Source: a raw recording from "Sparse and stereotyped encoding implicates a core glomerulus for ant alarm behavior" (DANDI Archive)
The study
The authors image odour-evoked calcium signals in the antennal lobe, the brain's first smell centre, of living clonal raider ants (Ooceraea biroi). They give alarm pheromones, general odorants or paraffin oil (negative control) to ask how alarm pheromones are represented across glomeruli, and how alike this is between individuals.

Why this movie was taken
It is one alarm pheromone trial, 48% 4-methyl-3-heptanol, given from 2.3 to 7.3 s. The ant is a worker 92-99 days into adulthood (ObirOrco-QF2, 15xQUAS-GCaMP6s, ie1-DsRed). GCaMP6s in olfactory sensory neuron axons brightens as calcium rises. Right antennal lobe; labelled up lateral, right anterior, but the picture may be rotated or mirrored. Left panel: fluorescence, dim planes brightened. Right panel: rise over the first two volumes, black 0% or less to white +195%; falls are not shown. Each frame is a maximum projection of 8 planes, 15 µm apart (35-140 µm deep), so depth is lost. 40 volumes, about 1.2 s apart, 0-47.18 s; 0.385 µm per pixel. Sideways shifts were corrected; depth drift and bleaching were not. Movement can cause speckle, patches or bright edges on the right.

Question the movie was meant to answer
Does fluorescence in the antennal lobe change around the odour pulse, and if so where, when and for how long?

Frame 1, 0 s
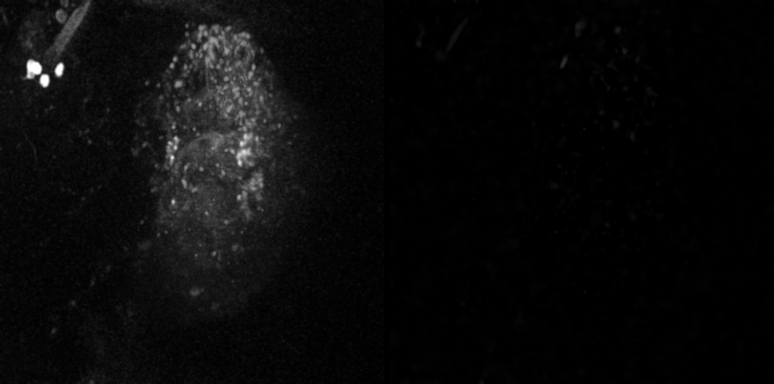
The antennal lobe is at rest here, about 2 s before the pheromone arrives. Olfactory sensory neurons in the antenna send axons into this lobe, and their terminals converge on glomeruli. In insects generally, neurons with the same odorant receptor share a glomerulus, so an odour's identity is read as which glomeruli are active. Clonal raider ants have about 500, reflecting their large receptor family. When an odorant opens receptor-Orco channels, the neurons fire, calcium enters their terminals through voltage-gated channels, and GCaMP6s brightens. Because the sensor is in Orco-positive sensory axons, the movie reports input to the lobe, not the output of projection neurons.

Resting fluorescence outlines an elongated lobe, with fine bright grains densest toward its lateral end and along its flanks, and dimmer neuropil medially. The grains may be axon bundles or terminals with more sensor or higher resting calcium, but some could be autofluorescent. The very bright bodies and rod outside the lobe are probably not sensory terminals, perhaps tracheal or other autofluorescent tissue.

The change map is almost empty, as expected for a volume that helps set the baseline; its faint flecks are probably noise or slight movement. The trial asks whether 4-methyl-3-heptanol, an alarm pheromone, recruits a few glomeruli or many, and for how long.

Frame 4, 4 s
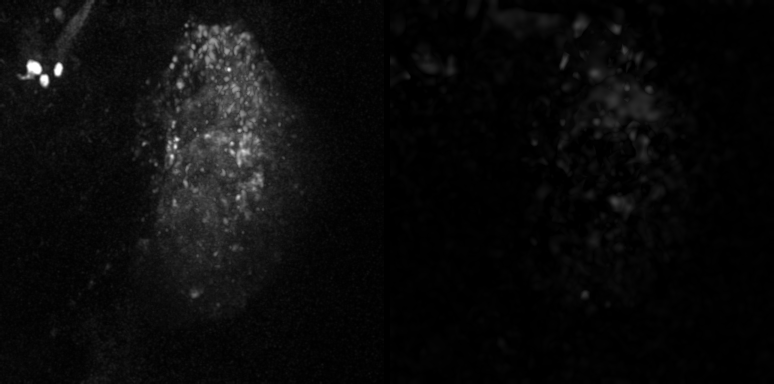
The sensory axons show no convincing response to the pheromone yet, about 1.3 s after the valve opened. A soft patch has risen in the lateral lobe toward its anterior flank, to about 24%, with a smaller spot further medially near the same flank. Both were already raised in the volume that began as the valve opened, so they started before odour is likely to have reached the antenna and charged terminals with calcium. In earlier work on this preparation, the first five volumes served as baseline because responses were not usually detected before then [PMC11265976]. In another trial of the same odour on this ant, similar lateral speckle appeared at 2–4 s and then vanished before any glomerulus responded.

Tissue movement is therefore the likelier cause: the rod outside the lobe and grains within it look altered, and the map also brightens outside the lobe. An early, weak calcium rise spread across several glomeruli cannot be excluded. The medial tip and the mid-lobe anterior flank are still essentially at baseline.

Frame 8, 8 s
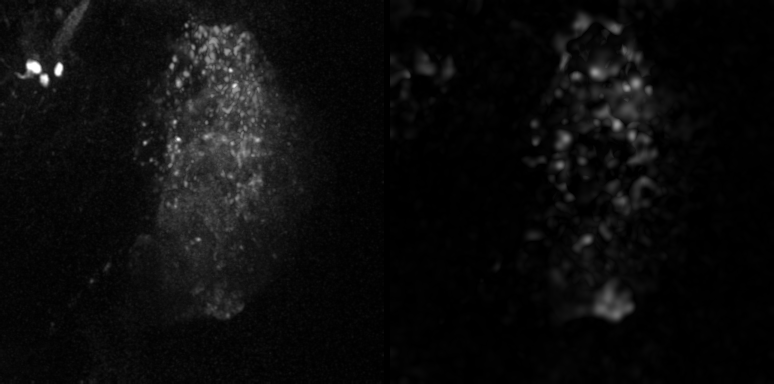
The first credible odour response now appears at the medial tip of the lobe, where sensory terminals brighten from about 6% at 6 s to 20% at 7 s and nearly 50% at 8 s, with matching brightening in the fluorescence. In another trial of 4-methyl-3-heptanol on this ant, the same place rises at the same time, while a trial with the ketone, 4-methyl-3-heptanone, leaves it dark. Earlier work describes one glomerulus, PGa, that responds to this alcohol but not to the ketone [PMC11265976]; the tip behaves like it, though its identity is a guess. A response late in the pulse is expected if odour takes seconds to reach the antenna and calcium then builds in the terminals.

On the anterior flank, mid-lobe, a faint arc joins at 8 s and may be a second glomerulus starting to respond.

The diffuse lateral patch and the smaller spot beside that flank stay raised, and specks come and go across the lobe. They began before the tip and have no counterpart in the other heptanol trial once its glomeruli respond, so they are more likely displaced tissue.

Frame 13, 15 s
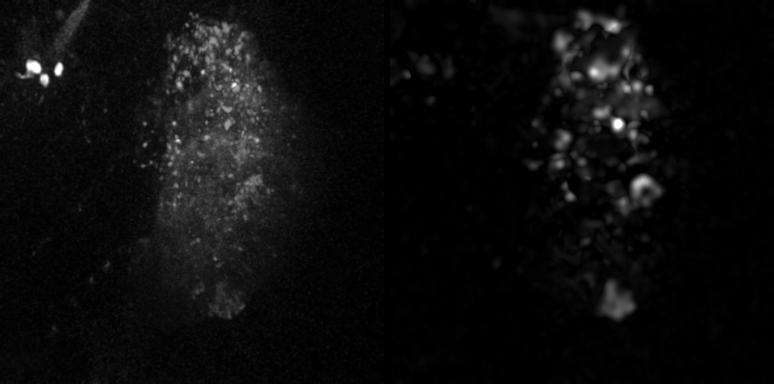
At least two glomeruli are now responding strongly to 4-methyl-3-heptanol, about 7 s after the valve closed. On the anterior flank, mid-lobe, the faint arc of 8 s becomes a nearly closed ring by 11 s and keeps strengthening to a mean rise of about 66% at 15 s. The medial tip peaks at about 71% at 11 s and stays near 50–65%. The ring is roughly 11 µm across and brightest on its lateral side, as if sensory terminals were concentrated at the glomerulus's rim.

Movement is a poor explanation, because the same two places brighten with nearly the same slow time course in another trial of this odour on this ant. The ketone 4-methyl-3-heptanone also excites the ring site but not the tip. That matches the broadly tuned PGb and alcohol-selective PGa of earlier work [PMC11265976], though I cannot confirm the identities here. Growth after valve closure suggests that odour lingers around the antenna or that the neurons keep firing.

Many other changes are probably displacement: grains near the lateral end rearrange, the lateral patch fluctuates without a clear peak, and a central spot flares at 10 and 15 s.

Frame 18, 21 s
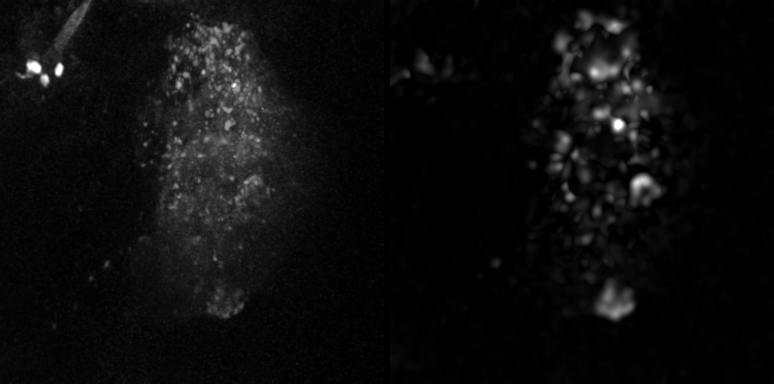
The two glomeruli hold a sustained response, more than 13 s after the pheromone valve closed. The mid-lobe ring reaches its peak of about 72% at 17 s and is still near 70% at 21 s, while the medial tip varies between about 47 and 67%. GCaMP6s would fade over a few seconds if the neurons fell silent, so their terminals are probably still being driven, perhaps by odorant lingering around the antenna or slow to leave the sensilla. Other trials of alarm odours on this ant show a similarly long response in the ring, so the plateau belongs to the sensory pathway rather than to a chance resting depth of the tissue.

The ring is stronger on its lateral side, so its terminals are unevenly loaded or unevenly sampled by the planes.

Movement continues around them. The central spot stays very bright, as a shifted grain would, small specks increase in the medial half, and the diffuse lateral patch fluctuates without following the ring or the tip.

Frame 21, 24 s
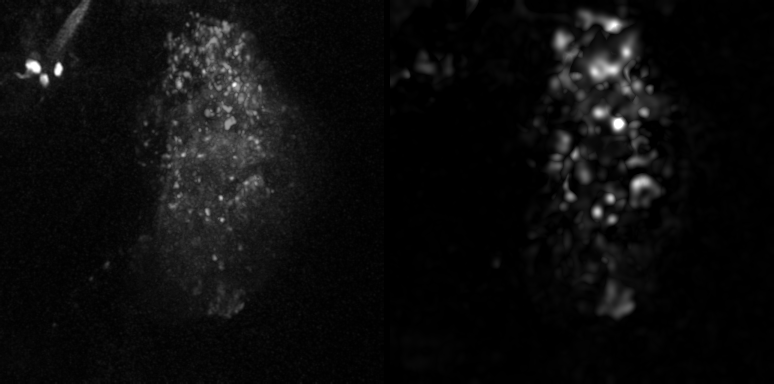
The glomerular responses begin to ease while the tissue shifts around them. The medial tip falls from about 67 to 43% between 21 and 22 s and then stays near 40%, and the mid-lobe ring slips from about 70 to 61%. A gradual fall of both sites over these seconds also occurs in another trial of the same odour on this ant, so calcium is probably starting to clear from the terminals. The abrupt part of the tip's fall, with an altered grain pattern, probably adds movement.

Three compact spots in the central neuropil, medial to the ring, are the main new feature. They begin to rise at 21–22 s, sharpen by 23 s and hold at 24 s. They match discrete grains in the fluorescence, each much smaller than the ring, and have no counterpart in the other alarm-odour trials on this ant. Small bright structures moving into an imaged plane fit best; spontaneous calcium in a few axon varicosities is possible.

The diffuse lateral patch dips and recovers without a trend, as before.

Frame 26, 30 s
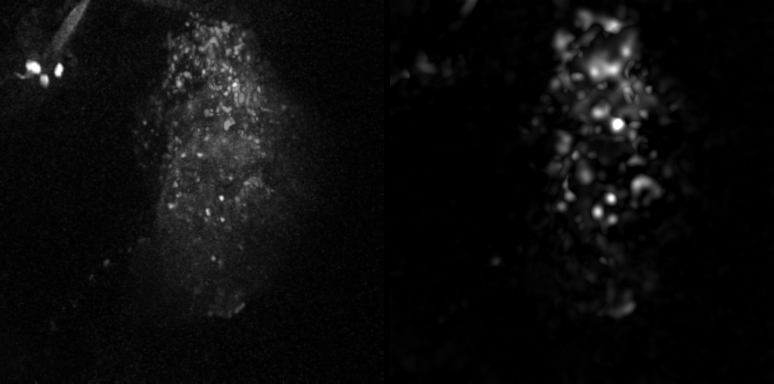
The two responding glomeruli are losing calcium, more than 22 s after the pheromone valve closed. The mid-lobe ring fades from about 61% at 24 s to 47% at 30 s, and the medial tip from about 40 to 22%. The ring opens on its medial side because that side was the weakest part of the rim and reaches the floor first, leaving an arc along the stronger lateral side. Another trial of this odour on the same ant shows a comparable slow decline, which fits odour washing out slowly or sensory firing tapering off. Bleaching or slow drift may exaggerate the fall.

Movement still shapes what is seen. The tip's rise jumps from volume to volume and its patch shrinks to a thin rim with loss of grains in the fluorescence, as expected if tissue slides partly out of a plane while calcium falls.

The three central spots strengthen while the ring and tip fade, so they do not share the odour response. The diffuse lateral patch persists without a steady decline, which also sets it apart from the responding glomeruli.

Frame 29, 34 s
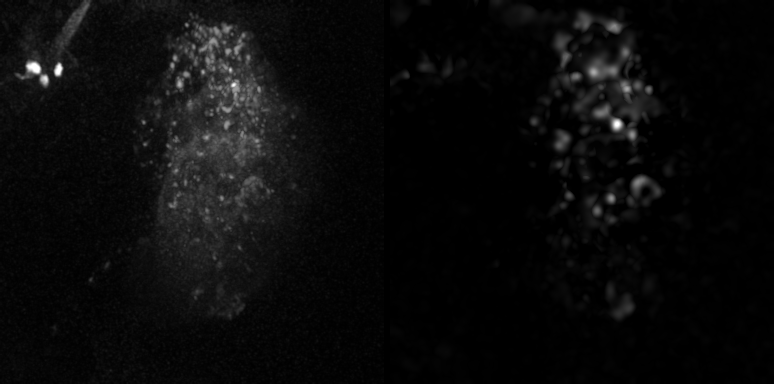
The brain probably moved abruptly between 33 and 34 s, on top of the slow decline of the glomerular responses. The lobe had been nearly steady since 30 s. Then, within one volume, the central spots dim by about half, many flank grains and a rounded posterior patch lose most of their rise, and grains in the lateral fluorescence rearrange. Calcium clearing from terminals would not redistribute grains or change so many unrelated sites at once. Muscle contraction or gut movement could tug the brain this way, but neither is visible here.

The mid-lobe ring looks more nearly closed and the medial tip more rounded, because other parts of each glomerulus come into the planes. Neither gains signal overall: the ring's mean rise continues down, from about 47% at 30 s to 32%, and the tip stays below 20%. This is a change of view, not renewed odour input.

The diffuse lateral patch dips only slightly, within its earlier fluctuation.

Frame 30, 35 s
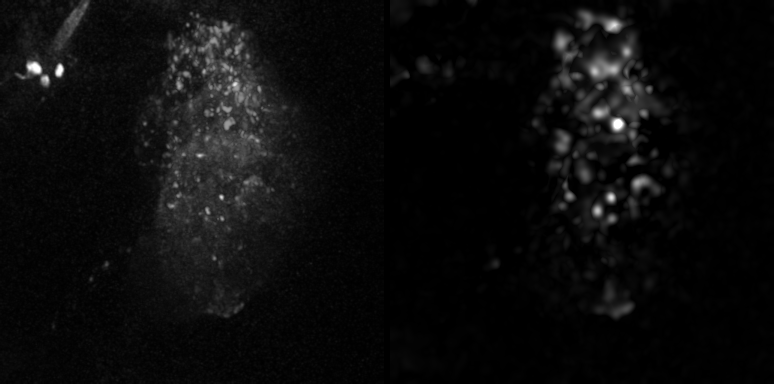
The brain has probably sprung back within one volume to the position it held before 34 s, now about 28 s after the pheromone valve closed. The lobe regains its 30 s pattern: the three central spots sharpen, with matching grains reappearing in the fluorescence, while the mid-lobe ring opens medially into an arc and the medial tip flattens to a thin rim. The 34 s change was a brief excursion, as a twitch or gut contraction pulling on elastic tissue might cause.

The two responding glomeruli change shape more than strength. The ring's mean rise goes from about 32 to 36% and the tip's from about 17 to 25%, so both remain on their slow decline from the odour response. Many unrelated grains regain their rise at the same instant, which a shift through the imaged planes explains and a new burst of sensory input would not.

The diffuse lateral patch strengthens along with the grains, so its signal depends at least partly on tissue position.

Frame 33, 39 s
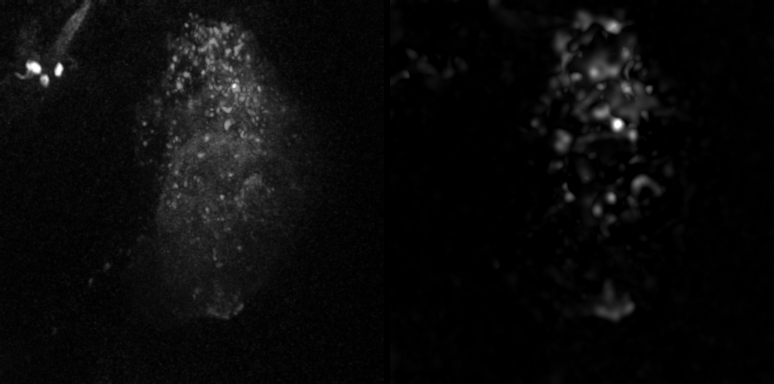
The brain has probably slipped back to the position it took at 34 s, between 36 and 38 s, and holds it at 39 s. Within one volume, many grains along the flanks and a rounded patch in the posterior half lose their rise, the brighter patches near the lateral end dim, and the central spots weaken. The fluorescence now resembles the 34 s volume more closely than the 36 s volume just before the step. The lobe therefore seems to switch between two positions, as repeated tugging on elastic tissue could produce.

Under this switching, the glomerular response to 4-methyl-3-heptanol keeps fading, about 30 s after the valve closed. The mid-lobe arc is down to about 23%, a third of its peak. The medial tip dims at 38 s and broadens by 39 s, staying near 12–24%, and its shape follows the tissue's position.

The diffuse patch toward the anterior flank loses roughly a fifth of its rise in this step and shows no comparable decline over time, so it still looks more like an offset than continuing odour input.

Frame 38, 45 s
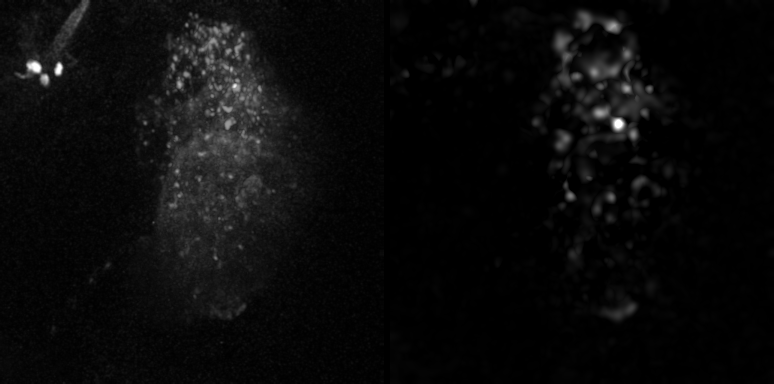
The brain keeps flicking between two positions while the odour response fades, almost 38 s after the pheromone valve closed. The lobe springs back at 40 s, slips again at 41 s, returns at 42 s and slips once more by 44 s, with flank and lateral grains gaining and losing their rise each time. At 42 s the medial tip almost loses its rise while those grains gain. Opposite changes at the two ends, reversed within one volume, suggest that the brain tilted or shifted unevenly in depth. Calcium shared by the sensory terminals would not do this. Muscle or gut contraction is a plausible but unseen cause.

The mid-lobe arc falls from about 29% at 40 s to 14% at 45 s, a fifth of its peak, and the tip ends near 15%. These two glomeruli are therefore close to baseline, even if drift and bleaching speed the apparent fall.

The central spots also end weaker. The diffuse lateral patch and the very bright spot beside it persist through the excursions, so they do not follow the glomerular decline.

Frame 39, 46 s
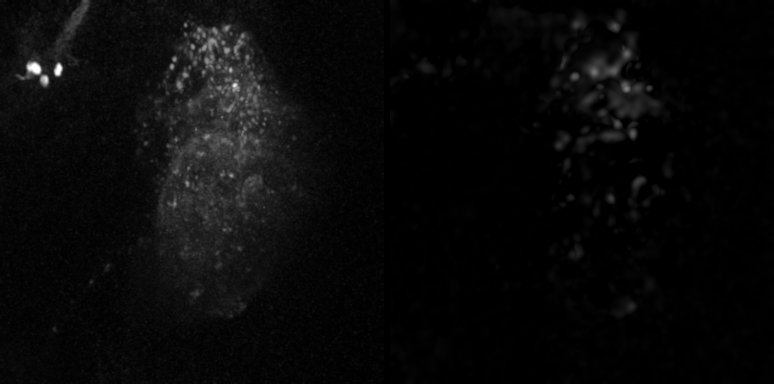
The lobe is displaced again within one volume, almost 39 s after the pheromone valve closed, probably by a stronger tug on the brain rather than by sensory input. The very bright spot beside the diffuse lateral patch loses almost all of its rise as its grain disappears from the fluorescence, which shows that it depended on position. The outermost grains at the lateral end dim or leave the planes, others there rearrange, and a curved posterior border emerges around the medial neuropil. Calcium clearance could dim terminals but would not rearrange the tissue so suddenly.

The mid-lobe ring is reduced to one arc, near 10%, and the medial tip to a small patch near 6%. Part of this drop belongs to the displacement, but both glomeruli had already fallen close to baseline.

The diffuse lateral patch loses about a fifth of its rise and otherwise survives. Its survival does not make it an odour response, since it never declined with the glomeruli; broad neuropil is simply less sensitive to a small shift than a single bright grain.

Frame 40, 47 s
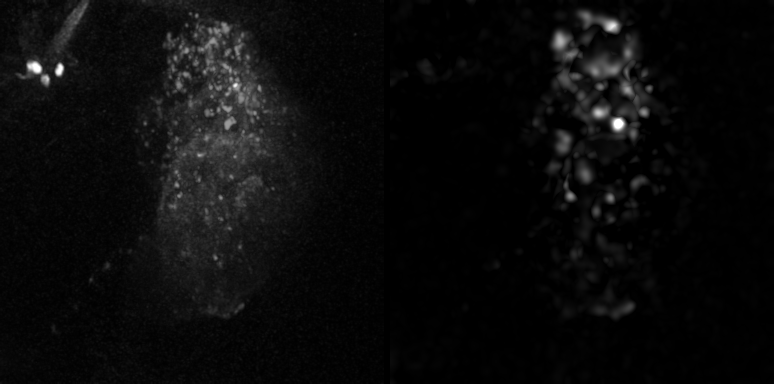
The lobe springs most of the way back within one volume, almost 40 s after the pheromone valve closed, so movement continues to the end of the trial although the odour response has nearly gone. Grains at the lateral end and on its posterior side return, and the curved posterior border fades. The very bright spot comes back with its grain in the fluorescence, and the posterior flank regains its patches as the medial tip flattens to a thin rim. Elastic rebound after a tug explains these linked changes better than new calcium entry.

The mid-lobe ring is only a faint arc, about 11% compared with its peak near 72%, and the tip is about 15% compared with 71%. These two glomeruli have almost recovered, while the displaced grains have not. That difference separates sensory calcium from movement: the first rose once and decayed over about half a minute, the second steps up and down.

The diffuse patch toward the anterior flank becomes more broken into spots but is no weaker overall, and it ends well above baseline without ever having declined as the glomeruli did.

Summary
Olfactory sensory neurons carry odour signals from the antenna to glomeruli in the antennal lobe. Odorants open receptor-Orco channels, the neurons fire, and calcium entering their terminals brightens GCaMP6s, so this movie reports input to the lobe. At 0 s the change map was nearly empty. The medial tip of the lobe brightened late in the pulse, from 7 s, and peaked at 11 s. A ring on the anterior flank, mid-lobe, started at about 8 s, passed half its peak by 11 s and peaked at 17 s. Both held a plateau to about 21 s and then faded slowly; by 47 s they were down to about a fifth of their peaks or less.

The brain moved throughout. A diffuse lateral patch and many grains rose from about 2 s and never clearly recovered, and central spots sharpened at 22–23 s. From 34 s the lobe switched back and forth between positions within single volumes, with the largest excursion at 46 s. These changes are best explained by a brain being tugged and rebounding.

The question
Yes, at two places. The medial tip responds from about 7 s and stays above half its peak until about 29 s; the anterior ring responds from about 8 s and stays above half its peak until about 35 s. Both places brighten with a similar slow time course in another trial of this odour on the same ant, and another ant given the odour also shows an anterior and a medial-tip response. The ketone 4-methyl-3-heptanone excites the ring site but not the tip. Sparse input of this kind agrees with earlier work, in which only a few of about 500 glomeruli respond to alarm pheromones [PMC11265976]. The early lateral patch (4 s) is probably displacement, because it begins as the valve opens, does not recur once the glomeruli respond in the other trial, and never decays. Drift and bleaching make the durations approximate. No paraffin-oil trial was available for comparison, and weaker responses could be hidden by movement.

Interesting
First, the tip is excited by the alcohol and not the ketone, and the ring by both (15 s). This resembles the reported glomeruli PGa and PGb [PMC11265976]. I am confident of the responses but only guessing the identities. Single-plane stacks aligned to a glomerular atlas would test them.

Second, the input outlasts a 5 s pulse by some 20–30 s. Odorant may linger around the antenna, or the neurons may keep firing. Measuring odour at the antenna with a photoionization detector while recording from sensilla would separate these. A long-lasting input might help keep an ant alarmed, which is a guess.

Third, the lobe shifts abruptly and often rebounds, most obviously after 33 s. Muscle or gut contractions could pull on the brain, perhaps as part of alarm arousal. Movement is likely; its cause and any link to pheromone are guesses. Filming the body during pheromone and paraffin-oil trials, and tracking ie1-DsRed if it labels stable structures here, would help.

